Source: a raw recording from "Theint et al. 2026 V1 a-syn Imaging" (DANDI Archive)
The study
Lewy body dementias involve alpha-synuclein aggregates in cortical neurons and impaired visual perception. Thy1-jRGECO1a mice were injected in primary visual cortex (V1) with alpha-synuclein pre-formed fibrils, which seed aggregates, or a control solution, then imaged awake through a cranial window over the following months. The authors ask how this pathology affects spontaneous and visually evoked activity.

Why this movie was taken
It is one of many recordings across mice, ages and depths, not chosen for what it shows; it may be uneventful. An awake, head-fixed mouse faces a black screen, with no visual stimulus, 8 months after injection; fibril or control is not stated. Upper-layer V1, 80 µm deep. jRGECO1a brightens when neurons and their processes fire; it does not report aggregates. Left: fluorescence, fixed contrast. Right: same field, dF/F against each pixel's 30th percentile in this clip, black 0% to white +60%; faint flickering grain is photon noise. 150 frames, 0 to 59.6 s, each averaging 4 raw frames (10 Hz), so about 0.4 s apart; an excerpt of 3000 raw frames. Pixel 1.1 µm. Rigidly aligned and smoothed; motion in depth remains, bleaching uncorrected.

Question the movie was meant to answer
What spontaneous calcium activity, if any, occurs in this field, where and when?

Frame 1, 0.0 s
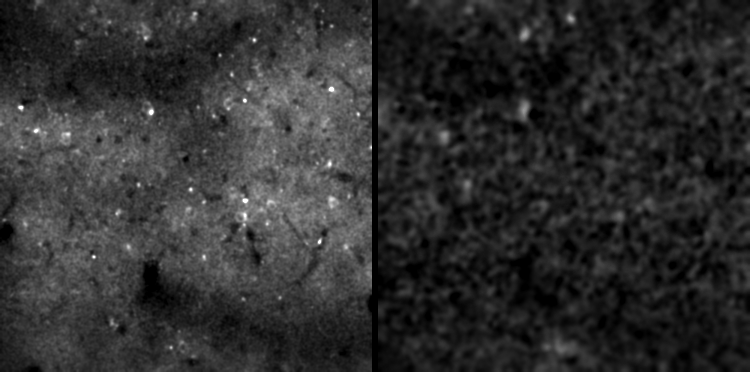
At 80 µm, this plane sits near the border of layers 1 and 2 in V1, where the apical dendrites of pyramidal neurons meet incoming long-range and local axons. Thy1-driven jRGECO1a fills many excitatory cells, usually more strongly in layer 5 than in layer 2/3 (PMC6181368), so the hazy glow is mostly neuropil: fine dendrites and axons too thin to resolve, probably including tufts of deeper cells. A few small rings are probably somata with indicator excluded from the nucleus. The compact bright points are probably indicator stored in lysosomes, known from these mouse lines (PMC6181368), which would not signal firing; lipofuscin or dendrites crossing the plane are alternatives. Blood vessels contain no indicator and appear as dark branching gaps, while the broad dim bands are probably shadows of larger surface vessels.

When a neuron fires, calcium enters through voltage-gated channels and jRGECO1a brightens, then dims as calcium is cleared. With a black screen, any activity should come from ongoing cortical and behavioural-state input, which the study asks whether synuclein pathology alters.

The clip opens with the neuropil modestly raised, about 7% above its resting level across the field, so dendrites and axons are already carrying some shared activity. A handful of weak local rises stand out near bright cells or points. One draws a faint ring against a bright point, as a weakly active soma would, although a dark edge there means slight displacement could contribute.

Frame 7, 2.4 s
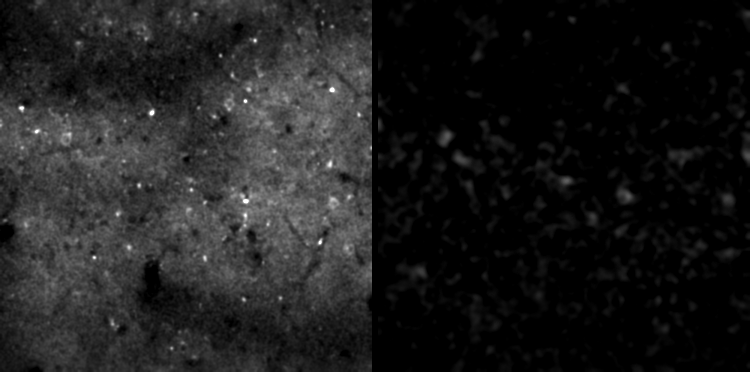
A brief, shared burst of activity passes through the neuropil, strongest in one lateral part of the field. Its dendrites and axons brighten from about 0.8 s, peak at 1.2 s and have largely dimmed by 1.6 s, while the large vessel beside them stays dark. Such a broad rise probably reflects many processes receiving or carrying near-synchronous input, as happens when cortical or arousal state fluctuates. No travelling front is resolved at this sampling.

A compact source within that patch outlasts the neuropil and fades by 2.4 s, so a local cell or dendrite probably fired more strongly. Elsewhere, a small cell-like structure had already risen at 0.4 s, peaked at 0.8 s, fell to less than half by 1.2 s and was gone by 1.6 s, consistent with a short spike burst. A large ring-shaped soma beside the central column of bright points is also raised at the 1.2 s peak.

By 2.4 s the neuropil has dropped below its opening level. In V1 of Thy1-jRGECO1a mice the somatic signal halves in about 0.11–0.18 s (PMC6181368), so calcium clearance can explain so quick a fall. The stored bright points keep their brightness through it, which argues against a change of focus.

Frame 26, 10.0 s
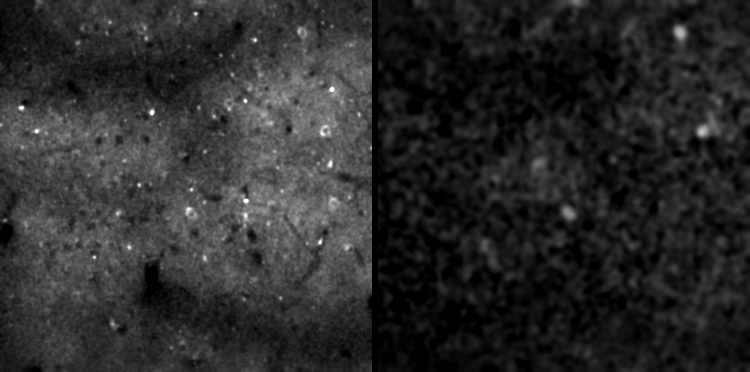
Several neurons now fire together. By 10.0 s three well-separated somata, barely distinguishable at 2.4 s, stand out as bright rings, as expected when calcium-bound jRGECO1a lights the cytoplasm around an indicator-poor nucleus. Their dF/F peaks sit directly on these rings. One of them had already fired alone at 5.2–6.0 s and was faintly raised again at 8.8 s. Surrounding neuropil brightens more weakly and broadly, so these cells probably spiked during a shared input fluctuation. Nearby stored bright points change little, so a shift in focus is an unlikely cause.

Before this, the neuropil rose weakly at 3.6–6.4 s, in changing parts of the field, then fell back by 7.2 s, probably modest network activity. A compact soma-like source near the small cells appeared at 3.6 s, brightened at 4.0 s, dipped, peaked at 6.0 s and was gone by 7.6 s. Because the indicator signal decays in a fraction of a second, this pattern points to repeated bursts from one cell. A second source in the same group rose only at 4.0 s.

Many of the brightest points show no matching dF/F rise, favouring stored indicator or lipofuscin over active processes.

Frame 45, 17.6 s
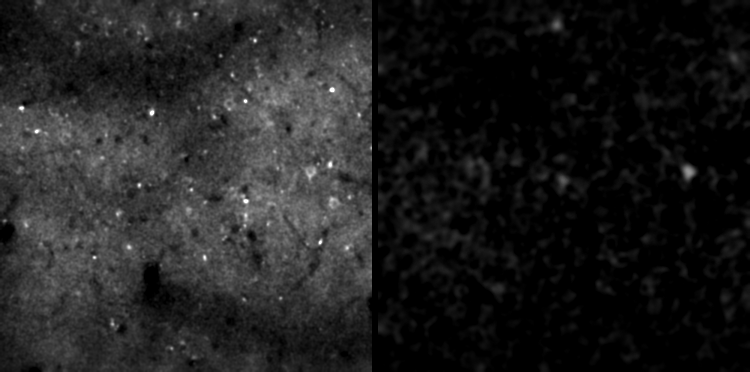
Upper-layer neurons become active in turn within two shared rises. From 10.4 s the neuropil stays raised, dips for one frame at 12.0 s, is high again at 12.4–13.2 s (about 10% above rest) and collapses by 13.6 s. Somata peak at different times inside it. A cell beside the lateral edge vessel fires strongly at 10.4–10.8 s and fades over the next second; the large ring-shaped soma beside the central bright points and a ring-shaped soma in the small-cell group come on at 10.8 s. At 11.2 s another soma and a straight oblique process, probably its dendrite, brighten together, so this cell probably fired a burst. Its excess has gone by 12.0–12.4 s, while a small source beside it peaks instead. The compact soma that fired at 4.0–6.4 s fires again at 12.8 s.

The three somata raised at 10.0 s had faded by 11.2 s. One was back at 12.8–13.2 s and another at 16.4 s, pointing to recurrent, sparse firing rather than a fixed ensemble.

After a deep lull, neuropil rises again at 16.4–16.8 s with several thin, branching processes, probably dendrites, and falls by 17.2 s. At 17.6 s the soma of 11.2 s is raised again, more weakly, with no clear process. The falls fit the indicator's fast decay, and stored bright points do not dim with them.

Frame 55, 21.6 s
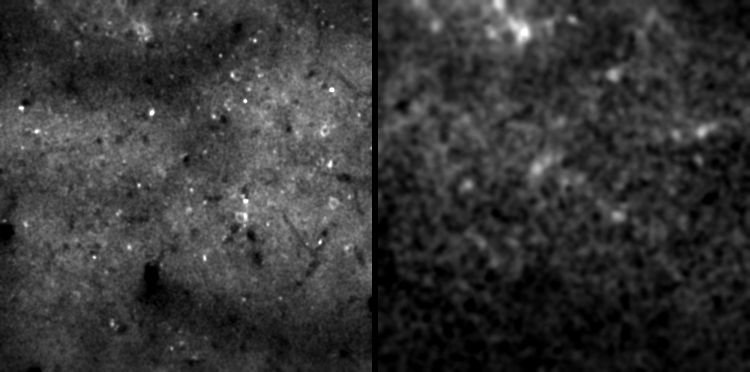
The upper-layer network moves from isolated firing into a broad shared rise. The neuron that was active at 17.6 s faded by 18.8 s, while another soma stayed raised from 18.4 to 20.0 s. Neuropil rose modestly at 19.6 s and then fell quiet. At 20.4 s two more cell-like sites came on; one peaked at 20.8 s and was gone by 21.6 s, while the other, the large ring-shaped soma beside the central bright points, is raised again. The compact soma seen at 4.0–6.4 s and 12.8 s fires once more at 21.2 s as the neuropil begins to climb.

Within 0.8 s of that lull, dendrites and axons brighten across much of the field, most strongly around a cluster where a soma-like structure stands out, while one side stays low. Several separate somata rise too, one along a short streak that may be its dendrite. Common excitatory or arousal-related input would explain this, with the cluster probably holding strongly spiking cells.

Bright points that store indicator stay unchanged beside these active cells, so the rise is not a change of focus or illumination. The lower baseline in the vessel shadow may exaggerate dF/F near the cluster.

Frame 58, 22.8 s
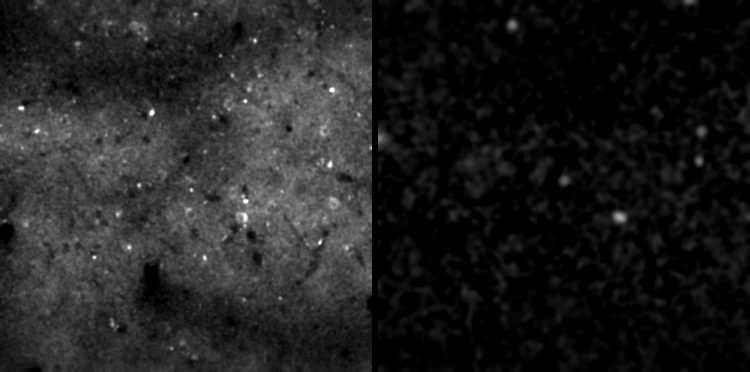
The shared burst peaks, then ends abruptly, leaving a few neurons still raised. At 22.0 s the neuropil is brightest in a lateral patch away from the first cluster, so input probably engaged different local processes in turn, though no travelling front is resolved. The patch has partly dimmed by 22.4 s, and by 22.8 s nearly all the neuropil is at or below baseline.

In the original cluster, broad activity narrows to one compact soma-like source beside the first peak, strongest at 22.0–22.4 s and weaker by 22.8 s. The large ring-shaped soma beside the central bright points brightens at 22.0 s, remains high at 22.4 s and is still raised at 22.8 s. Since a single burst should decay within a fraction of a second, these somata probably kept spiking after the shared input had weakened. The short streak has gone, so its dendritic identity remains uncertain.

The final fall is fast and field-wide, but it is within the indicator's decay time, and the stored bright points hold their brightness through it. An abrupt loss of shared input is therefore the simpler reading than movement out of focus.

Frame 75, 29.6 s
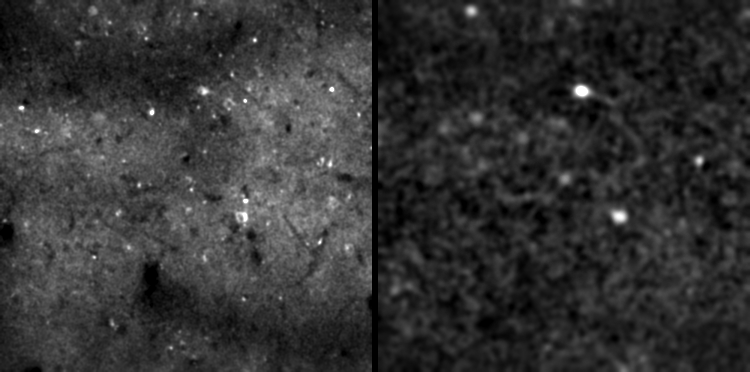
After the shared burst, the network stays mostly quiet for about six seconds, while individual neurons keep firing. The large ring-shaped soma that was brightest at 22.8 s fades almost completely by 23.6 s, then builds again from 24.0 s to a second peak at 24.8 s and is gone by 25.6 s. This is a second bout of spiking during quiet neuropil rather than slow clearance from the shared burst. A separate ring-shaped soma lights up at 27.2–28.0 s and has mostly faded by 28.4 s. A soma at an upper corner fires at 28.8–29.2 s.

At 29.2 s the compact soma near the small cells, last raised at 21.2 s, reaches the top of the dF/F scale, its raw brightness more than doubling, and a thin, curved process extends from it, still faintly visible at 29.6 s. That pairing points to a spike burst spreading calcium through one cell and its dendrite. By 29.6 s the large ring-shaped soma fires again, a few others rise, and neuropil brightens modestly across the field, consistent with shared input. The strong cells lead this broad rise by a frame or more.

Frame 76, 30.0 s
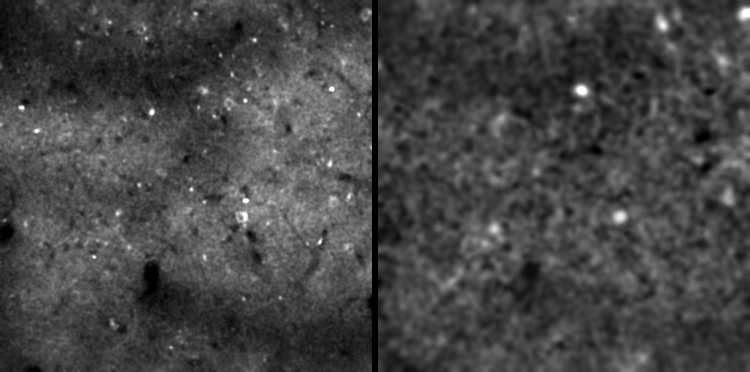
The network goes from a few strongly firing cells to a shared rise within one frame, as expected when common excitatory or arousal-related input reaches many upper-layer neurons. Dendrites and axons brighten across most of the field, to about 15% above rest, while the large vessel stays dark, which argues against a uniform change in brightness.

The compact soma that was strongest at 29.6 s is still high but has dimmed in raw fluorescence, and its curved process no longer stands out, so its burst is probably ending and calcium is clearing faster from the thin dendrite. The large ring-shaped soma also weakens slightly. Two other sources vanish, while new ones appear, including compact sources near short oblique streaks, possibly dendrites. The upper-corner soma, lit at 28.8–29.2 s and low at 29.6 s, flares again, so it fired a second burst.

A few dark spots open in the dF/F around bright points and around the soma that fired at 27.2 s. These structures are not brightening while the neuropil around them does, as stored indicator and a silent cell would behave. The tissue may also have shifted sideways slightly here, but by less than a micron.

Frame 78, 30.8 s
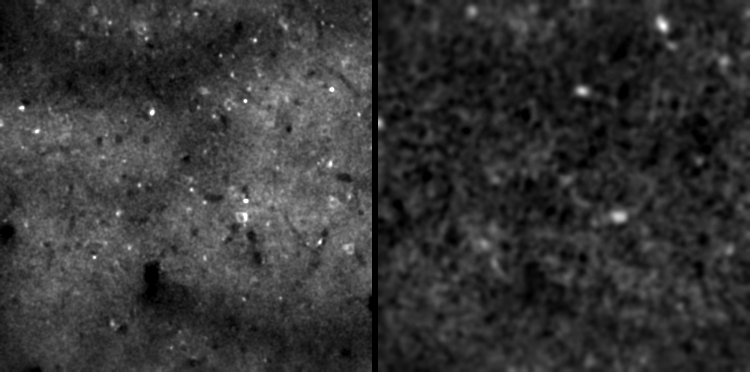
The shared rise starts to drain, but slowly. Dendrites and axons are still broadly raised at 30.4 s, nearly as high as at 30.0 s, and by 30.8 s they have lost about a third of the rise while remaining about 9% above rest. With an indicator that decays in a fraction of a second, this gradual fall means that the common input is weakening rather than stopping.

The large ring-shaped soma beside a stable bright point rises slightly to a peak at 30.4 s and remains high, which favours continued spiking. A compact source in the upper field follows a similar course. The compact soma that was strongest at 29.6 s dims sharply by 30.4 s but keeps a smaller excess. Another ring-shaped soma comes on at 30.4 s and has mostly faded in dF/F by 30.8 s, consistent with a brief burst.

The upper-corner soma falls to less than half its excess by 30.4 s. Two persistent signals broaden sideways by 30.8 s, in keeping with a very small lateral tissue shift. That shift is far too small to explain the turnover between cells.

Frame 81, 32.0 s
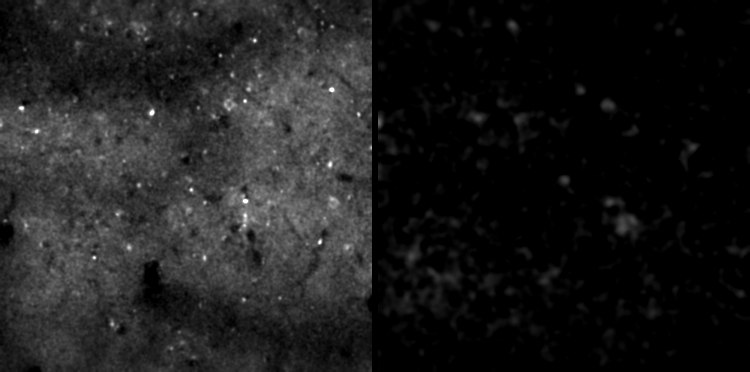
The network falls into its deepest lull since the shared rise. Neuropil dims stepwise from 31.2 s and is at or below baseline nearly everywhere by 32.0 s, as expected if common input has weakened and calcium is clearing.

Individual neurons still fire on the way down. At 31.2 s, three sources rise in the small-cell region at the upper margin. The strongest stays high at 31.6 s and is only faint by 32.0 s, consistent with a short burst. A ring-shaped soma in the upper lateral field also brightens at 31.6 s and has lost its excess by 32.0 s.

The large ring-shaped soma stays bright at 31.2 s, then drops sharply and its ring is no longer visible at 32.0 s. A row of stored bright points beside it remains and now stands out alone. The brightest of these points has not changed, so the cell has probably fallen silent rather than moved out of the plane; other silent somata in this field also lose their rings. The weak excess left at 32.0 s lies mainly on one small neighbouring point, which may be a separate process.

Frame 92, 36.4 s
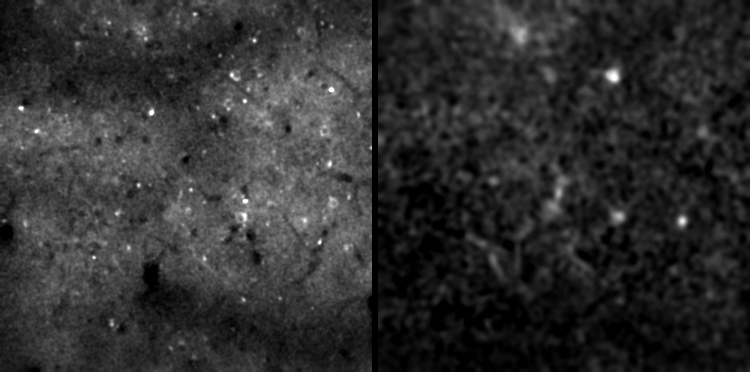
The network leaves its lull through a few neurons firing in turn, then joins a broader rise that also lights individual processes. Activity is almost absent at 32.8 s. Neuropil brightens on one side at 33.6 s and subsides by 34.4 s. The compact soma near the small cells, which fired at 29.2–30.0 s, comes on with it, peaks at 34.0 s, dips, and peaks again higher at 34.8–35.2 s while the neuropil is quiet; it is gone by 36.4 s. Two bursts fit this better than one prolonged one. A smaller oblique source deeper in the field is strongest at 35.2 s.

The large ring-shaped soma is raised again from 34.4 s with its ring restored, so its silence at 32.0 s was a pause in firing.

By 36.4 s neuropil is raised widely, strongest around the upper small-cell region. The ring-shaped soma last strong at 10.8 s and a compact source come on strongly. Several thin streaks also brighten nearer the large vessel, probably dendrites carrying backpropagating spikes or local calcium events; whether they belong to one neuron is unresolved. Stored bright points nearby do not brighten with them, so these processes were probably activated rather than moved into view.

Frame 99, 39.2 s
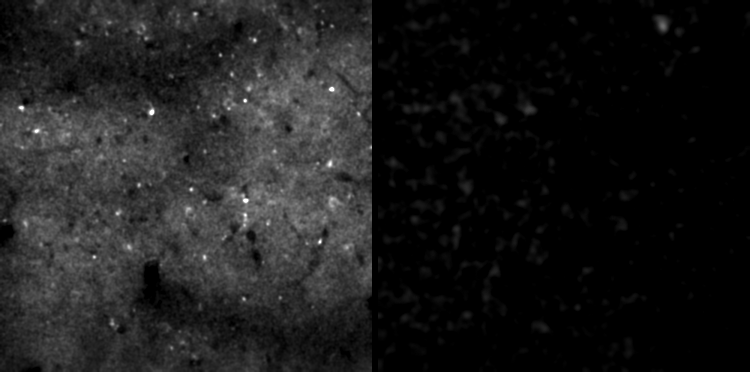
The network's broad activity breaks up, recovers to a second peak, and ends in another deep lull. Most thin streaks near the large vessel fade by 36.8 s, but the clearest one is still lit then and only lost at 37.2 s, with a faint return at 37.6 s. This repeated lighting of one line fits a dendrite better than a passage through the plane. The ring-shaped soma in the small-cell group stays bright at 36.8 s but is faint by 37.2 s, consistent with a burst ending. The large ring-shaped soma outlasts it, weakening at 37.6 s.

After a dip at 37.2 s, neuropil rises again and peaks at 38.0 s, higher than at 36.4 s, so shared input returned. A ring-shaped soma next to the brightest stored point fires strongly at that peak, with a process extending from it, and fades over 38.4–38.8 s; the stored point itself stays put. At 38.4 s a soma near the upper lateral corner and other compact sources come on.

By 39.2 s nearly all activity is gone, except a weak source near, but not at, that corner soma's position, where a compact cell had fired at 30.4 s. The large soma is silent again, leaving its row of stored points, one of which flared separately at 38.4–38.8 s.

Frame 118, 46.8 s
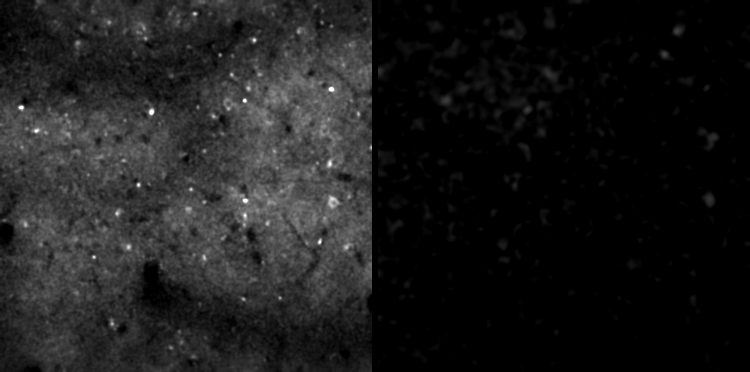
Upper-layer firing becomes sparse and sequential, with strong responses in different cells about a second apart. A weak neuropil rise at 39.6–40.8 s with several compact sources, one of them right beside the large ring-shaped soma, gives way to a deep lull by 41.6 s. The soma with the long, straight oblique process that fired at 11.2 s is raised at 42.4 s and fires strongly at 43.2 s, and the same process lights up with it, probably its dendrite carrying backpropagated spikes. Both have dimmed by 44.4 s, when a round soma on the opposite side reaches the top of the dF/F scale; the stable bright point beside it stays put, so a sideways shift is an unlikely cause. That cell is nearly gone by 45.2 s, and at 45.6 s the compact soma near the small cells comes on with a short tail. At 46.4 s a soma with a tapering process fires beside another ring-shaped cell. Such transients fit brief spike bursts.

The large ring-shaped soma shows its ring during the 41.6 s lull but is silent at 44.4 s, when neuropil is modestly raised, so its firing does not simply follow the neuropil. By 46.8 s only weak sources remain.

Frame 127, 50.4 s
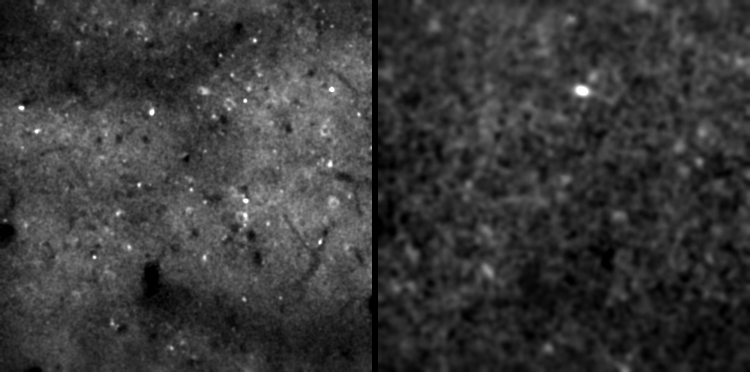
Upper-layer activity leaves its lull as short, sequential bursts, then a broader rise. After weak sources at 47.2 s, three well-separated sites come on by 48.0 s: a ring-shaped soma in the upper small-cell group, the large ring-shaped soma beside the central column of bright points, and a structure with several thin branches radiating from a bright centre. The last lies where a compact source outlasted the neuropil burst at 1.2–2.0 s. It is probably a dendritic branch point, perhaps in the apical tuft of a deeper pyramidal neuron, lit by a dendritic calcium event or backpropagating spikes. Only one faint line of it remains at 48.4 s and it is gone by 48.8 s, which fits a brief event.

At 48.8 s a different soma and a short oblique streak, probably dendritic, are raised while the neuropil is nearly silent. At 49.6 s the ring-shaped soma next to the brightest stored point, which fired at 38.0 s, is active again.

By 50.4 s neuropil brightens widely, suggesting shared input. A compact source reaches the top of the dF/F scale near, but not at, the upper soma active at 48.0 s; it is the same compact soma that fired at 29.2 and 34.8 s.

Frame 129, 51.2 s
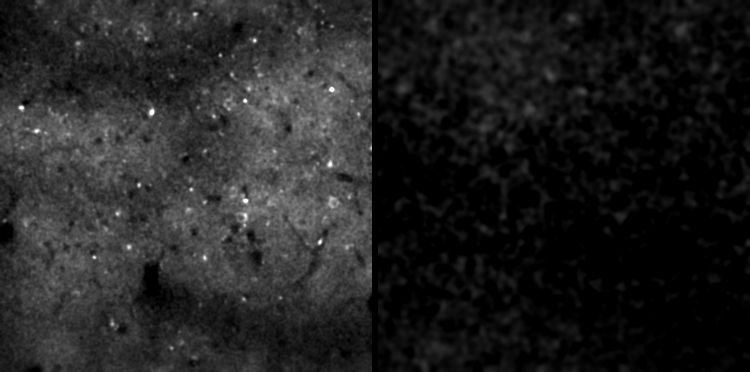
The shared rise lasts one more frame, then collapses into another deep lull. The compact upper source that peaked at 50.4 s has already dimmed sharply by 50.8 s, as expected after a short burst. Meanwhile other sites come on: a neighbouring source, the ring-shaped soma near the upper lateral corner that had fired at 38.4 and 46.4 s, and a small oblique structure at the place of the 48.8 s streak, perhaps a soma or dendrite segment. Neuropil stays raised, strongest in the upper field, so shared input probably still recruited different processes there.

By 51.2 s dendrites and axons are at or below baseline nearly everywhere, with only a weak excess in the upper field. Both compact upper sources and the corner soma keep faint signals at unchanged positions, which fits calcium still clearing. The oblique structure has nearly vanished in one frame. The field drops from about 12% to 2% above rest in that frame, a pace the indicator's decay allows, and the stored bright points do not dim, so the common input probably stopped abruptly.

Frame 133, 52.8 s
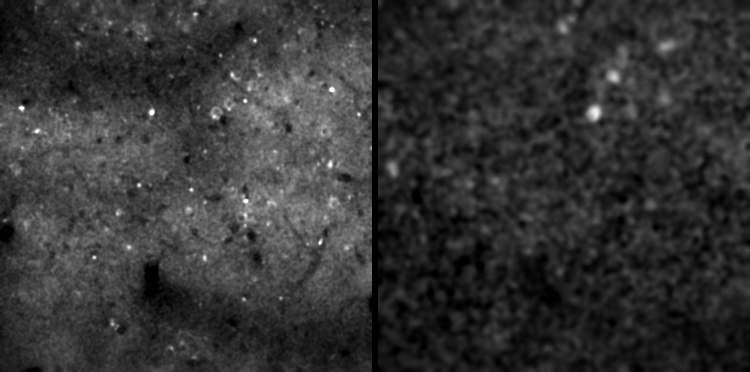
The upper-layer network leaves the lull through a few neurons firing in turn, then joins a modest shared rise. Neuropil stays low through 52.4 s. The compact upper soma, read at 51.2 s as calcium clearing, brightens again at 51.6 s before vanishing, so it probably fired anew. The oblique structure of 50.8 s also returns at 51.6–52.0 s. A soma-like source at the lateral edge is raised at 51.6–52.0 s, lost at 52.4 s and back by 52.8 s, and a small source above the large vessel flickers on at 52.0 s.

In the upper small-cell group, the ring-shaped soma that fired at 36.4 s comes on at 52.0 s, and a second ring-shaped soma below it at 52.4 s. Both strengthen at fixed positions, and by 52.8 s the lower one is brightest. This stepwise build-up before the neuropil rises favours repeated spiking over displacement. Dendrites and axons then brighten almost field-wide within one frame, probably from shared input; stored bright points do not brighten with them.

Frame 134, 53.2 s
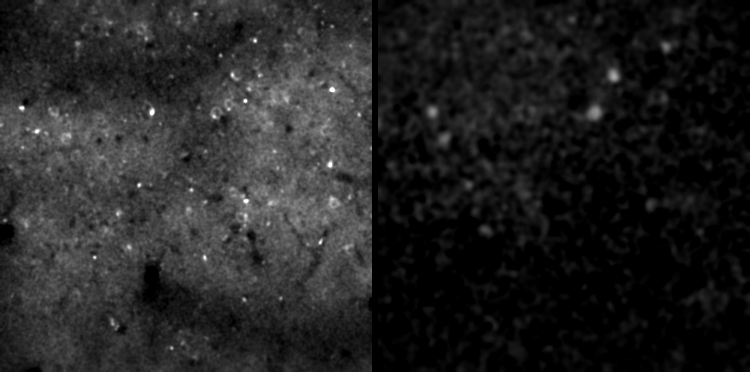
The shared rise ends within one frame, while a few neurons outlast it and others come on. By 53.2 s dendrites and axons are at or below baseline across most of the field, with only a faint excess left around the upper lateral region opposite the small-cell group. Common input has probably weakened.

In the small-cell group, the lower ring-shaped soma dims but stays raised, and the compact source above it loses less. Both hold their positions, and since the neuropil signal has already cleared, continued spiking is the likelier reason. The lateral-edge source has gone, fitting its intermittent behaviour.

Across the field, two neighbouring somata, not evident at 52.8 s, now show rings with matching dF/F peaks, so they have probably started to fire just as the shared input left. They brighten in raw fluorescence while the neuropil around them falls, and the stored bright points keep their brightness, so a change of focus is an unlikely cause.

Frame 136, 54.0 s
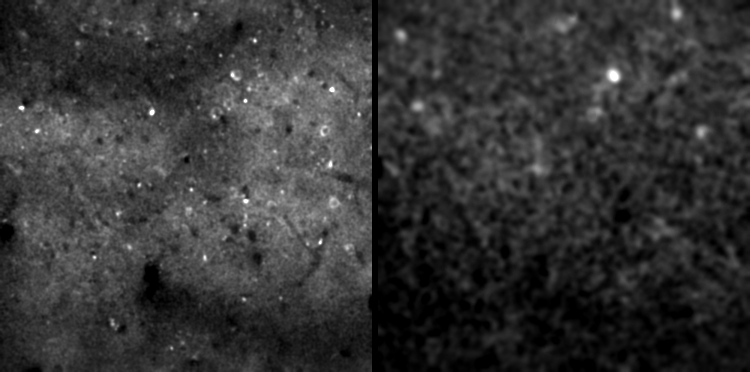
One neuron in the small-cell group fires through both the lull and the next shared rise. The source that was only moderately raised at 53.2 s reaches the top of the dF/F scale by 53.6 s and stays there at 54.0 s, with a matching rise in raw fluorescence. Fresh spiking therefore fits better than residual calcium clearing. It is the ring-shaped cell beside a bright point that fired at 10.8 and 36.4 s. The ring-shaped soma below it loses its excess at 53.6 s and is weakly raised again at 54.0 s.

Neuropil is still quieter at 53.6 s, so this cell's strongest response does not need field-wide input. Dendrites and axons then brighten within one frame, least around and below the large vessel, probably from shared input. A different ring-shaped soma and a short streak, perhaps a dendrite, appear with them.

The two somata newly raised at 53.2 s lose their dF/F peaks by 53.6 s, and their rings are barely visible at 54.0 s, consistent with brief bursts. In the central column, the large ring-shaped soma and the stored points do not brighten, so they show as dark holes in the dF/F as the neuropil rises around them.

